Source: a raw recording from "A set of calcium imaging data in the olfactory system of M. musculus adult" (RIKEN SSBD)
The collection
In vivo two-photon GCaMP imaging of adult mouse olfactory sensory neurons, their axon terminals in glomeruli, and mitral/tufted cells, made to compare activity during nasal airflow (natural breathing, artificial sniffing or continuous flow) and during odors at several dilutions. This is one recording of many, not chosen for what it shows; it may be uneventful.
What is filmed: olfactory bulb mitral/tufted cells (dendrites in glomeruli, inferred) in a living mouse; GCaMP variant not recorded. The file label is read as guaiacol 1:1000 with continuous airflow instead of sniff pulses; the odor itself may be pulsed. Stimulus times are not recorded; onset near 54 s is inferred from other trials of the series. Both panels show the same 509 x 24 µm strip, 0.66 µm per displayed pixel (enlarged 3x). Top: fluorescence in gray, fixed contrast, lightly smoothed. Bottom: dF/F against the 47-52 s mean, blurred by 4 µm: black no change, red +30%, yellow +80%, white +150% or more, blue -25%, cyan -50%. 207 frames, 0.106 s apart, each the mean of 3 scans, cover 47.0-68.8 s of a 76 s recording. No motion or bleaching correction, so drift or bleaching can appear as dF/F change; detector offset is not subtracted.
Question: does fluorescence change during the recording, and if so where, when and in which direction?

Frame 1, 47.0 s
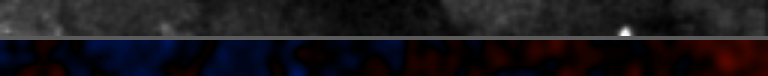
The mitral and tufted cells are the bulb's output neurons, and this strip probably cuts through their apical dendritic tufts in several glomeruli. Each glomerulus normally gathers axons from sensory neurons expressing one odorant receptor; their glutamate depolarizes the tufts directly and through external tufted cells, and calcium entering the dendrites brightens GCaMP. Periglomerular and short-axon cells inhibit the same tufts and sensory terminals, so an odor can raise calcium in some glomeruli and lower it in others. Sensory neurons also respond to airflow pressure, and sniffing normally paces this input. Here continuous flow should remove most of that rhythm, so the trial asks what guaiacol does to output cells without sniff-timed drive.

The cells now appear to be at rest, about 7 s before the inferred odor onset. GCaMP fluorescence is dim and diffuse, in broad patches of neuropil parted by darker gaps that could be glomerular borders or vessels. One small, very bright body could be a soma or a heavily labelled process; its brightness alone does not mean activity. Calcium departs only weakly from baseline, slightly below it over much of one half and slightly above toward the end beyond the bright body. Ongoing spontaneous activity could do this, as could slow drift, and one frame cannot separate them.

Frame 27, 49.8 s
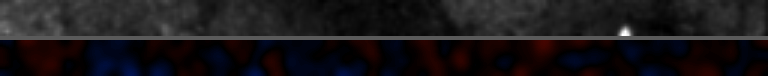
The output cells stay at resting activity, with no sustained calcium response anywhere along the strip, as expected if odor has not yet arrived. Dendritic calcium wavers weakly around its mean and reverses within about half a second. The middle neuropil is slightly up at 48.0 s. At 48.4 s the tufts at the end far from the bright body are up while those in the patch just before that body are down, and by 48.8 s both have lost or reversed that change. The uneven start at 47.0 s was gone by 47.4 s, so slow drift is an unlikely cause.

Some of these swings span roughly 80 to 130 µm and stop at the dark gaps, as at 49.3 s. That hints at tufts within one glomerulus fluctuating together, probably through shared spontaneous sensory input, external tufted cell bursting and dendritic coupling. Small brain movements in depth could mimic this. The bright body holds steady, so it shows no sign of activity.

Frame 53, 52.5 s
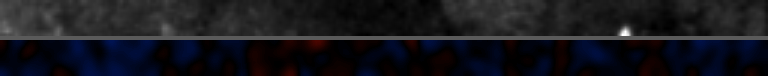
The output cells remain at rest, with no sustained calcium rise or fall before the inferred odor onset. The longest departure is in the tufts at the end far from the bright body, which stay slightly below baseline, by 2-7%, from about 50.6 to 51.6 s and have recovered by 52.5 s. That is too weak and brief to count as a response.

Two short swings roughly follow the neuropil patches. The tufts between the dark middle zone and the bright body rise by a few percent near 52.0 s and dip by 52.2 s, while the patch next to the far end rises at 52.1-52.2 s, by up to 7%, and falls below baseline by 52.5 s. Because they peak at different times, a single strip-wide cause such as a laser fluctuation is unlikely. Independent spontaneous drive to each glomerulus would fit: the two halves of a patch waver together, while distant patches do not. The bright body again stays steady and the tissue does not shift sideways, which weakens local movement as a cause.

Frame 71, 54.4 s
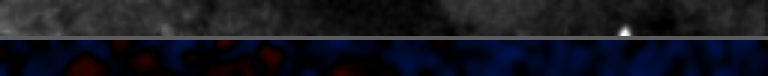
The output cells show no sustained response as the inferred odor onset passes, though one glomerulus-sized patch flickers slightly more than before. Between the far-end tufts and the dark middle zone, dendritic GCaMP fluorescence rises by about 8% at 54.1 s over roughly 65 µm, at first stopping at the gap on its far-end side. About 0.1 s later the neighbouring patch toward the far end is up by a similar amount. The first patch was slightly below baseline at 53.8 s, and both are back near it by 54.4 s. A brief burst in the two glomeruli, probably driven by sensory or external tufted cell input, could do this; the tissue does not shift sideways, though movement in depth remains possible. Its timing near 54 s does not make it an odor response.

The neighbouring patch also lifts briefly, by about 6%, at 53.0-53.1 s and is back by 53.2 s, so it shows flicker rather than a lasting rise. By 54.4 s, tufts across the bright-body half lie about 4% below baseline. Early inhibition is possible, but the dip is weak, crosses the patch borders and resembles earlier swings; only persistence would support it.

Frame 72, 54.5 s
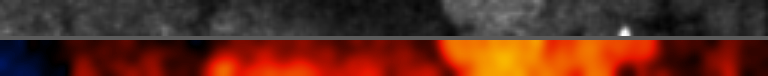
The output cells now appear to respond: within about 0.1 s, dendritic calcium jumps across most of the strip, far beyond the earlier flicker. The strongest rise, roughly 60-70%, is in the tufts just past the dark middle zone. It starts sharply at that patch's border and weakens toward and just beyond the bright body. The patch on the other side of the middle zone rises about 25%, locally up to about 50%, and the next one toward the far end about 10%, while the far-end tufts stay slightly below baseline.

Near-synchronous sensory input to several glomeruli, amplified by external tufted cells, would explain this, and the unequal sizes would fit different receptor sensitivities or input delays. The timing matches the inferred guaiacol onset, though a pressure step from valve switching could also drive sensory neurons. The bright body neither shifts nor clearly brightens, which argues against sideways movement; movement in depth remains possible until the rise persists.

The weak dip at 54.4 s reversed at once, so it gives no support for early inhibition.

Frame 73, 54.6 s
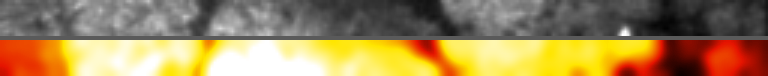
The output cells' response both strengthens and spreads, so the odor-timed drive now reaches almost every glomerular patch in the strip. The tufts just past the dark middle zone, which led at 54.5 s, nearly double to about 110%. Those on the other side of the zone overtake them and reach 150% or more beside the next gap. The neighbouring patch rises above 130%, and the far-end tufts go from slightly below baseline to about 40%, so their lag was not lasting inhibition.

The patches start one after another within about 0.15 s, the leading tufts first and the far-end tufts among the last. This stagger probably reflects differences in receptor sensitivity and in how soon external tufted cells are recruited. In other work, juxtaglomerular cells of one glomerulus begin within tens of milliseconds of each other, while the overall spread of onsets covers about 150 ms [PMC6397951]. The middle zone itself now rises by about 80-100%, so it probably holds dim responsive neuropil, though scattered light may contribute. A narrow border beside it and the tissue just beyond the bright body change least. Fine texture brightens in place, further weakening sideways movement as a cause. Guaiacol and a pressure step both remain possible triggers.

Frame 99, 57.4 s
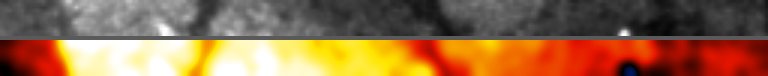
The output cells settle into discrete bouts, one about every 0.6 s, rather than one continuous response. In the tufts past the dark middle zone, dendritic calcium crests near 54.8, 55.3, 55.9, 56.5 and 57.1 s and drains part-way in between; the two strongest patches exceed the scale at every crest and fall to about 60-80% in the deeper troughs. This even beat was absent at rest, so it came with the odor. Guaiacol delivered in pulses within the continuous flow would explain it best, and other continuous-flow trials on this strip show the same spacing; free breathing or network bursting would be less regular.

The patches crest in sequence, with the leading tufts ahead of the strong patches by just under 0.1 s. The far-end tufts respond fully only to the first pulse: they reach about 130% at 54.8 s, collapse to 20% by 55.25 s, and then manage only 15-25%, about 0.2 s behind the leader. Sensory adaptation or lateral inhibition by short-axon and periglomerular cells could quench them. The leading tufts weaken much less, from about 120% to 95%.

A small process or soma in the patch beside the far end, faintly visible at rest, lights up and outlasts the troughs, so it clears calcium more slowly. The older bright body's decrease reflects a tissue shift of about 1-2 µm, too small to cause these responses.

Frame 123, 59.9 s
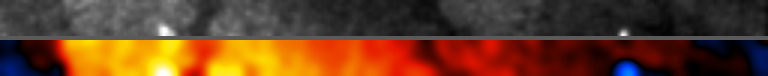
The output cells keep answering in bouts at a steady 0.6 s interval. In the leading tufts, dendritic calcium crests near 57.7, 58.3, 58.9 and 59.5 s at a nearly constant 90-95%, so this patch has stopped adapting. At 59.9 s the cells are in the next trough: about 40-65% in the strongest patches, 20% past the dark middle zone and near baseline beyond the bright body. Intervals this even fit externally paced odor pulses better than residual breathing or network bursting, although no stimulus record is available.

The patches run in sequence. In each cycle the tufts just past the dark zone rise and fall first, the two strong patches follow by just under 0.1 s, and the far-end tufts last, by nearly 0.2 s. A single frame can therefore catch one glomerulus rising while its neighbour falls. Glomerulus-specific input delay would produce this, and uniform movement in depth cannot.

The far-end tufts crest at only about 13-16%, and their outer edge dips to about -10 to -15% between crests. Because they lag, the dips fall while their neighbour is rising, so delayed weak input followed by inhibition is as likely as direct suppression. A slight tissue shift, shown by the bright body's deepening loss, adds a little to the edge's deficit.

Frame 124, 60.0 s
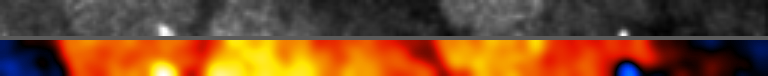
The output cells begin their tenth bout, again in the order seen at odor onset. Within about 0.1 s, the tufts just past the dark middle zone go from 20% to about 60%. The rise starts sharply at that patch's border and weakens toward the bright body, where tissue near baseline reaches about 40%, and ends just beyond it. On the other side of the middle zone the tufts gain only modestly, while the patch beside the far end is still falling from the previous bout, from about 65% to 50%.

The same patch has led every bout since 54.5 s, so these glomeruli probably receive the earliest or steepest input each time. The bout arrives on the 0.6 s schedule, which favours recurring sensory drive, most simply pulsed odor, over network bursting, though a locally excitable circuit could also lead repeatedly. The bright body's deficit does not change with the bout, and opposite changes elsewhere argue against uniform movement. The far-end edge stays near -10 to -15%; at this phase of each cycle it has not yet received its late input, so the dip adds nothing to the case for lateral inhibition.

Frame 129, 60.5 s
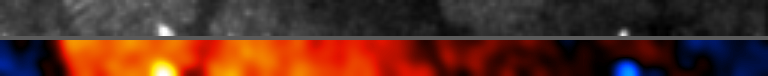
The output cells run through one 0.6 s cycle, and the excitation crosses the strip in order. The tufts just past the dark middle zone reach about 90-95% at 60.1-60.2 s. The patch beside the far end leaps from about 50% to above 150%, peaking with its neighbour at 60.2 s. The far-end tufts crest last, at only 10-15% near 60.3 s. Decay follows the same order: by 60.5 s the leading patch is near baseline, while the strongest patches still hold about 50%.

Rhythmic sensory input with glomerulus-specific latency would explain this repeated sequence. The cycle keeps the same 0.6 s length as all those before it, which fits timed odor pulses better than residual breathing. The decay, to about a third of the peak within some 0.3 s, shows that this indicator in these tufts can follow such a rhythm; stable borders and staggered peaks argue against movement as its source.

The far-end edge does join, late, before dipping again to about -10%, which fits weak delayed input followed by inhibition better than continuous suppression. The leading patch is now lower than in any previous trough, so the next bout should be about to start if the pulses continue.

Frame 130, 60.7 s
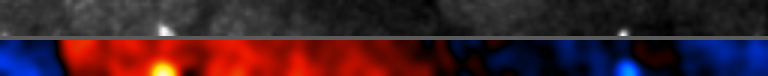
The output cells fall past the point where the next bout should have begun, so the pulsed drive has probably stopped. Dendritic calcium drops almost everywhere within about 0.1 s: the two strongest patches go from about 50% to 25%, well below their earlier troughs. The leading tufts past the dark middle zone, which at this phase of earlier cycles were already rising again, pass from just above baseline to slightly below it. The tissue beyond the bright body reaches about -10%, and the far-end edge is near -15 to -20%.

Calcium clearance without new sensory input explains the decay. The first undershoot could come from periglomerular and short-axon cell inhibition suppressing resting activity, perhaps also presynaptically at sensory terminals. Movement in depth cannot be excluded, but the tissue shows no new sideways shift at this step, and the bright body's deficit barely changes, which argues against strip-wide dimming. The small process beside the strongest tufts stays well above its surroundings, so it clears calcium more slowly.

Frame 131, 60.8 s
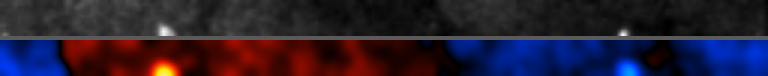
The output cells sink further with no new bout, and the undershoot becomes clear in the glomerulus that led each cycle. Its tufts, only just below resting level at 60.7 s, now reach about -10 to -15% right up to their border with the dark middle zone. The two strongest patches fall from about 25% to 10-15%, still above rest, while the far-end edge stays near -20%.

The leading patch emptied first and now goes lowest of the driven patches, as early excitation followed by periglomerular and short-axon cell inhibition would predict. The losses in this step differ, about 15 percentage points in the strong patches, 9 in the leading patch and only 2-4 at the two ends of the strip, so each patch is relaxing from its own level rather than sharing one dimming. The bright body's steady deficit agrees. The small process dims too but stays far above its surroundings, so its signal is probably partly slowly clearing calcium.

The bout that began at 60.0 s was therefore the last so far; at the 0.6 s interval the next is now overdue.

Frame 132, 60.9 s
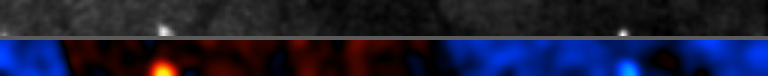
The strongly driven output cells finish clearing calcium, while the glomerulus that led each bout sinks below rest more slowly. The tufts on the far-end side of the dark middle zone drop from about 10-15% to within 5% of baseline, with small areas now at or below it. The leading patch, by contrast, deepens only slightly, to roughly -15%, and the far-end edge stays near -20%.

A shared focus change should dim both sides alike, so this split favours calcium clearance after delayed excitation. The undershoot could reflect inhibition of resting activity. A sideways displacement does not explain it, because the shift that dimmed the bright body was complete before these tufts fell below rest.

The small process remains far above its surroundings, as slow calcium clearance from a larger compartment would allow. No new bout has begun 0.9 s after the last one started, although all earlier ones came every 0.6 s.

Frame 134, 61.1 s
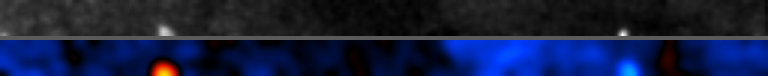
The last driven output cells now drop below rest, so no glomerular patch in the strip holds an odor-evoked calcium rise. The tufts between the far-end edge and the dark middle zone pass through baseline at 61.0 s and reach about -5 to -10% by 61.1 s. The leading patch stays lowest, near -20%, while the far-end edge recovers slightly, from about -20% to -15%, against its neighbour's fall. Such opposite changes could fit relief from lateral inhibition as the neighbour quiets, though the shift is small.

Clearance alone should stop at rest, so something has lowered the floor. Feedback inhibition, spent sensory drive or afterhyperpolarization could silence resting activity. The bright body's displacement was already complete while these same patches were still strongly active, so it does not account for their new fall; an unseen focus change remains possible but would have to spare the far-end edge. The small process stays bright but keeps fading smoothly, as slow calcium clearance predicts. No new bout has started in about 1.1 s, so at least one expected 0.6 s pulse has been missed and the drive has probably ended.

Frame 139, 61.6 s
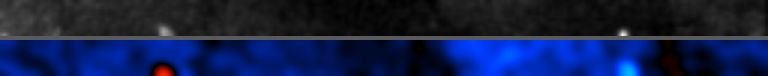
The output cells settle into a quiet period below their resting level, with no new bout about 1.6 s after the last began. The glomerulus that led each bout holds steady at -20% or slightly lower, stopping sharply at its border with the dark middle zone. The tufts toward the far end, driven hardest earlier, ease only from about -5% to -10 or -15%. This slow approach to a floor fits spent sensory drive with lingering inhibition or afterhyperpolarization reducing spontaneous activity. The border-matched depth favours a glomerulus-specific effect. The tissue displacement that dimmed the bright body is too small to explain it: lining the tissue up again leaves the deficits in place, and companion trials of the same strip show the same dip in the leading patch without such a displacement.

The small process fades progressively from about 80% to 35-40%, without a matching change in the tissue around it. Slow calcium clearance explains this well; it decays several times more slowly than the surrounding tufts did. The far-end edge stays near -10% rather than recovering further, which adds no support for relief from lateral inhibition.

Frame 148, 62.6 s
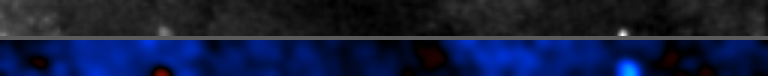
The output cells stay quiet below rest, with no new bout about 2.6 s after the last began, so the guaiacol-timed drive has probably ended. Within that quiet, the glomerulus that led each bout starts a partial recovery. Its tufts hold near -20% until about 62.0 s, then ease to roughly -15%, and closer to -10% beside the dark middle zone. The strongly driven tufts near the far end show no such recovery and stay around -10 to -15%, so the two sides converge.

The patch that emptied first and sank lowest is thus first to rise, as expected if inhibition or afterhyperpolarization wanes in each glomerulus on its own schedule. The bright body's unchanged deficit means any displacement there persists, so refocusing would not readily explain this local recovery. Tissue beyond the bright body is already within about 5% of rest, so a strip-wide offset or bleaching does not account for the loss elsewhere.

The small process keeps fading, to about 20%, which further supports slow calcium clearance.

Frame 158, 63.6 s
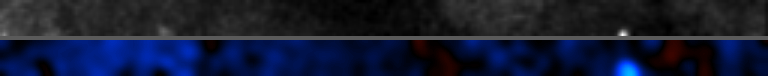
The output cells stay quiet for a third second since the guaiacol-timed bouts stopped, and their glomeruli return toward rest on separate schedules. The tufts that led each bout rise from about -15% to roughly -5%, mostly after a slight dip at 62.8 s, while tissue beyond the bright body is already at rest or faintly above. The patch beside the far end, among the most strongly driven, stays near -15%, with a sharp border against its neighbour, which sits nearer -5%.

The two sides have thus crossed over rather than simply converged, which a strip-wide offset or drift cannot explain alone. Waning inhibition or afterhyperpolarization, longer where excitation was stronger and later, would fit. A local focus change remains possible, since the bright body's deficit persists.

The small process reaches its resting level by about 63.4 s yet remains faintly visible, so its long signal was probably slowly clearing calcium rather than a structure newly in focus.

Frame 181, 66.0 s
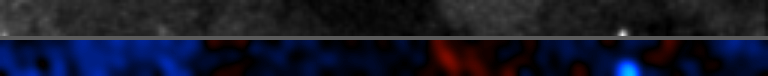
The output cells remain without a new bout for a sixth second, and their recovery is slow and uneven. The tufts beside the far end, among the most strongly driven by guaiacol, still sit at about -10 to -15%; their brief easings at 64.0 and 65.0 s both reverse within half a second. Their neighbour drifts from about -5 to -10% toward rest. The leading glomerulus is mostly back at rest, while its margin beside the dark middle zone rises progressively to about +10%.

Renewed spontaneous input after inhibition wanes could raise calcium there. However, the gain hugs one border instead of filling the patch, and the tissue has moved by about 1-2 µm toward the far end and toward the strip edge that cuts the bright body. Lining the tissue up again removes most of the margin's rise, so I would not call this edge a rebound.

The persistent loss next to the far end is different: the same alignment leaves it unchanged. Companion guaiacol trials of this strip show it too, one of them with almost no displacement, whereas acetophenone leaves this patch slightly above rest. That favours a lasting, odor-specific drop in activity, through inhibition, afterhyperpolarization or spent sensory drive, over drift, though these cannot be told apart here.

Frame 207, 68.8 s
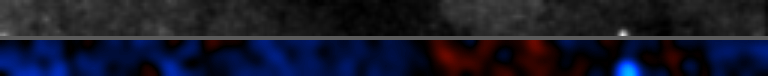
The output cells end the clip without another guaiacol-timed bout, about 8.8 s after the last began, and show only weak, local flicker like that seen before the odor. At 66.5 s the leading glomerulus rises by about 10% across most of its width, then falls back by 66.7 s, leaving mainly the raised margin beside the dark middle zone. Such a brief, patch-wide rise suggests spontaneous drive is reaching these tufts again, though it is little larger than resting swings. The lasting margin still fits a small tissue shift, since the bright body's deficit persists.

The strongly driven tufts beside the far end hold near -10%, sharply bordered, until 68.4 s. By 68.8 s they are at about -5%, while their neighbour dips to about -5 to -10%. Waning inhibition or a spontaneous burst could lift them, and opposite changes argue against uniform drift. Similar easings at 64.0 and 65.0 s reversed, so these last frames cannot establish recovery.

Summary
Mitral and tufted cells, the bulb's output neurons, take input from sensory axons in glomeruli; local interneurons inhibit both. Calcium entering their dendrites brightens GCaMP. From 47.0 to 54.4 s the cells showed only weak, brief, patch-sized fluctuations. At 54.5 s calcium jumped first in the tufts just past the dark middle zone, and by 54.6 s in nearly every patch, from about 40% at the far end to 150% or more in the strongest. The response then ran as ten bouts at an even 0.6 s interval, the last beginning at 60.0 s. The leading tufts weakened only from about 120% to 95%, while the far-end tufts reached about 130% on the first bout and 10-25% on all later ones. After the tenth bout calcium drained below rest by 61.1 s. No bout followed, and patches recovered slowly and unevenly to 68.8 s. Sensory drive from pulsed odor, shaped by local circuits, probably explains this.

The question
Yes. Fluorescence rises across almost the whole strip from 54.5 s, strongest between the far-end tufts and the dark middle zone, and recurs every 0.6 s until about 60.5 s (frames 54.6 and 60.5 s). It then falls about 5-20% below baseline, deepest in the leading patch (61.6 s), and recovers in most patches by 68.8 s, but not fully beside the far end. The decrease is mostly not displacement: a 1-2 µm shift explains the bright body's loss and a raised patch margin, but aligning the tissue leaves the patch deficits in place. Its true size is uncertain because detector offset is not subtracted. The tissue at the far-end edge also dipped to about -10 to -20% between its weak late crests. Guaiacol is the likely trigger; without stimulus times or an odorless trial, a valve pressure pulse remains possible.

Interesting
1. Ten bouts come 0.60 s apart under nominally continuous flow, with no such rhythm before or after. Guaiacol and acetophenone continuous-flow trials on this strip repeat it, whereas periodic-airflow trials also show a 0.6 s rhythm before the odor. Pulsed odor in steady air is the simplest cause; breathing or network bursting is unlikely. High confidence in the rhythm, moderate in the cause. Test: record odor concentration, valve timing and breathing, then vary pulse interval.

2. The same patch leads every bout; the strong patches follow by just under 0.1 s and the far end by nearly 0.2 s, and only the far end loses most of its response after the first pulse. Glomerulus-specific input latency, plus adaptation or lateral inhibition at the far end, could produce this. High confidence in the order, low in the mechanism. Test: faster imaging of sensory terminals and output cells together, with GABA receptors blocked locally.

3. Glomeruli undershoot rest and recover on separate schedules. The leading patch dips deepest and recovers within about 3 s in both continuous-flow odors, while the patch beside the far end stays low for seconds after guaiacol but not after acetophenone. Inhibition, afterhyperpolarization or spent sensory drive could cause this. Moderate confidence that it is activity rather than drift. Test: image a calcium-insensitive marker alongside GCaMP and interleave odorless trials.

